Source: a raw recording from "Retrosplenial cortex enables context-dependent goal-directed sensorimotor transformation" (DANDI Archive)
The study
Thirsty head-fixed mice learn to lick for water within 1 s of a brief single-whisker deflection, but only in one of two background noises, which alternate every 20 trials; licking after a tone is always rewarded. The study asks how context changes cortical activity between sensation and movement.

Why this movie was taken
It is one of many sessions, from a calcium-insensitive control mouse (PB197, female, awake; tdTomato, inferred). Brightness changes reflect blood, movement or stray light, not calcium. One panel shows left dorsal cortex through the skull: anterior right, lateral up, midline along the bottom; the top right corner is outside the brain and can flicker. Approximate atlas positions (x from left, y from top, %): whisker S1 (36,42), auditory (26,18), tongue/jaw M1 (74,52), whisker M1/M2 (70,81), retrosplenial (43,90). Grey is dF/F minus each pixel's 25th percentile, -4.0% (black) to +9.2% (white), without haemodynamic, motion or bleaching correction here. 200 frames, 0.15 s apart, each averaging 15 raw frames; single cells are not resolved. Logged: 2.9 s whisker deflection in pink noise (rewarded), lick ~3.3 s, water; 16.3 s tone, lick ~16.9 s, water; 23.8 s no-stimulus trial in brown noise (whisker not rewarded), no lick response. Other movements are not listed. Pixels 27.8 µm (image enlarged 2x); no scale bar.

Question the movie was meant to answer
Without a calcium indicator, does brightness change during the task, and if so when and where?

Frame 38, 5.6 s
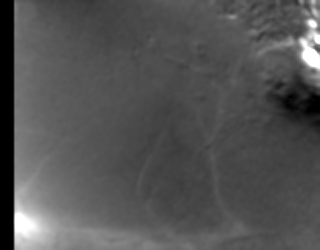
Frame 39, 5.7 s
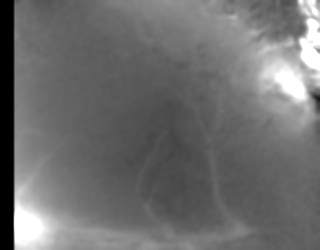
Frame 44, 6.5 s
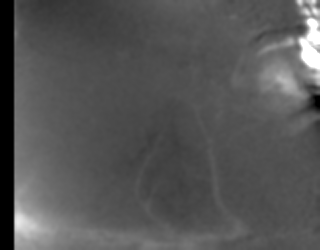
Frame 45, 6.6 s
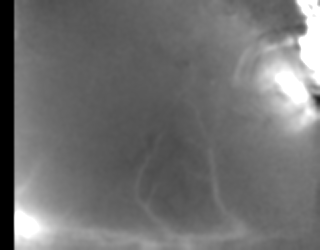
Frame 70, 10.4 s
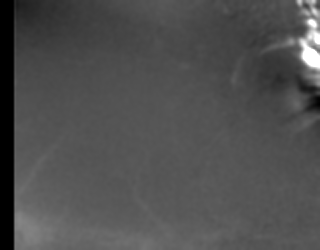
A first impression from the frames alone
Dark branches come first and the middle vein brightens later, as in an arteriole-to-vein sequence. Seen: while the dark branches form (5.1 s, 17.9-18.8 s) the middle vein is faint. It becomes clear by 5.6-6.8 s and stays distinct to 8.4 s, as the branches disappear. In the second trial it is very faint at 18.8-18.9 s, clear at 19.5 s and strong at 20.4 s, with side branches visible, after the licking posture has been released. Known: hyperaemia delivers more oxygen than is used, so draining veins become more oxygenated shortly after arterioles dilate, which can lighten them at some wavelengths. Inferred: one-photon tdTomato imaging may be resolving separate arterial volume and venous oxygenation phases. Vein brightness would then not mean less blood. Bright veins at cue onset (3.1, 16.5 s) are too early for this and need another cause.

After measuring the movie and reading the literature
Arteries darken first, veins peak a second later
In 4 of 8 readable events, from two mice without a calcium sensor, thin artery-like branches over the cortex darkened and a neighbouring vein was brightest about one second later, as when fresh blood floods in through arteries and then washes through veins, but the cause was not measured.

Two things the claim needs are missing. One wavelength cannot separate venous oxygenation from venous volume, and focus was not measured. What follows supports an order of events; the mechanism is inferred.

The dark branches are real and look like a small pial arterial tree between two veins draining to the midline. I measured each vessel against its flanks, which removes smooth shading. After the whisker-trial lick the branches were deepest at 6.0 s and the middle vein brightest at 7.2 s; after the tone lick, 19.05 and 20.1 s. The same paths moved to 42 vessel-poor places gave at most a third of the darkening. Profiles are symmetric, so sideways movement did not draw them.

The reader's account holds for the middle vein. The anterior vein brightens before the branches darken, and only its late maximum follows them by a second. The reader flagged these early bright veins. Their step takes about 0.3 s, too fast for oxygen washout; movement, light or a fall in venous blood, as in locomotion (PMC11931294), are candidates. The phases overlap, and trial 2 cross-correlation hardly prefers a lag (+0.3 s).

Across movies, 4 of 8 readable events show dark branches and then a vein peak: two here, one of three lick trials in another session of this mouse, and one of three events in mouse PB196. The PB196 case followed a whisker trial without a lick response, so the sequence is not specific to logged licks. One PB196 event was reversed, with veins going dark after the arterial tree; three events were unclear; PB198 was spoiled by motion. A session of this mouse without lick responses had no dark-branch event.

Vein contrast also follows tissue brightness (r 0.79), and veins can brighten without new dark branches. A bright vein is therefore not a specific sign of arterial dilation.

The filters (563 nm in, 590-700 nm out) suit arterial volume darkening arteries and deoxyhaemoglobin loss lightening veins. I favour arterial dilation followed by venous oxygenation for the late component of the clear events, at about 0.65. Percentile subtraction, averaging and excerpting set zero and sign but would not make a one-second lag.

The sequence is known: a wide-field review describes arteriolar volume increase and later whitening of veins at 630 nm (PMC5003860). The source passages I searched report absent early sensory activation in tdTomato controls, not vessel phases. What remains new is a small instance in uncorrected red fluorescence, useful as a caution.

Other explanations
1. Venous narrowing or volume fall (less blood, brighter vein). For: fast step of the anterior vein at the cue (-0.37 to +0.41 in 0.3 s), too quick for oxygenation; locomotion causes an early HbT fall in draining veins (PMC11931294). Against, for the late peak: it follows arterial darkening. One wavelength cannot exclude it. About 0.15 for the late peak.
2. Stray light, light path or focus change as the licking posture ends. For: the vein rises around the end of frontal darkening (5.4-5.6, 18.8-18.9 s); follows tissue, r 0.79; movement also occurs in the PB196 event. Against: branches darken while veins brighten; the vein rises 1-2 s beyond the end of the posture; at 17.1 s tissue is brighter than at 20.1 s yet middle-vein contrast is far lower. Focus was not measured. About 0.15 as main cause; it probably contributes.
3. Sideways displacement. Against: negligible one-sided profile. Below 0.05 here; paired edges are seen in PB198.
4. Calcium: excluded if the inferred tdTomato line is right.

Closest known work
Nearest: PMC5003860 (opened, passages): wide-field reflectance; arterioles gain HbT with little HbR change, veins lose HbR as oxygenated blood washes in and whiten at 630 nm in the later phase. Same biology. Left as new: only that it can be glimpsed in single trials of uncorrected tdTomato fluorescence in a lick task.
PMC11931294 (opened, passages): awake mice, arteries and veins separated; early HbT fall in draining veins at locomotion, a candidate for the early vein step. Differs: locomotion, spectroscopy.
PMC8285666 (opened, passages): tdTomato controls in a whisker-to-lick task; negative signal about 1 s after a visual stimulus in visual cortex, positive in midline and frontal regions. Same kind of control; no vessel sequence in the passages read.
PMC12119086 (opened, passages): GFP changes attributed to vessel dilation and oxygenation; widefield and two-photon.
PMC11177117 (opened, passages): jRGECO1a imaging with HbO/HbR reflectance; a method.
PMC3556776 (opened, passages): awake rat haemodynamics; no matching sequence in the passages read.

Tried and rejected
Whole-pattern artery and vein templates: the filter's dark flanks beside bright veins leaked into the artery template. They gave zero lag in PB197 (r 0.89 main clip, 0.91 no-lick session) and +0.3 s in PB196 (r 0.46, circular-shift p 0.46); these go against a lag but are unreliable. The first PB196 dark path lay beside the middle vein; replaced by an artery path taken from a different event. Alignment failed once on a software argument, replaced by grid search (r 0.76, 0.66). Regression: adding dark branches to tissue brightness raised middle-vein R2 from 0.35 to 0.79, best at +0.75 s of the lags tried; for the anterior vein best at 0 to -0.75 s. Averaging and excerpting: 0.15 s frames cannot make a 1 s lag; subtracting a fixed 25th percentile per pixel sets sign and zero but not timing; 0.8 px smoothing cannot draw branches; trial joins cut rec_16214345 near its vein peak. The authors' dF/F baseline was not re-derived from raw counts.

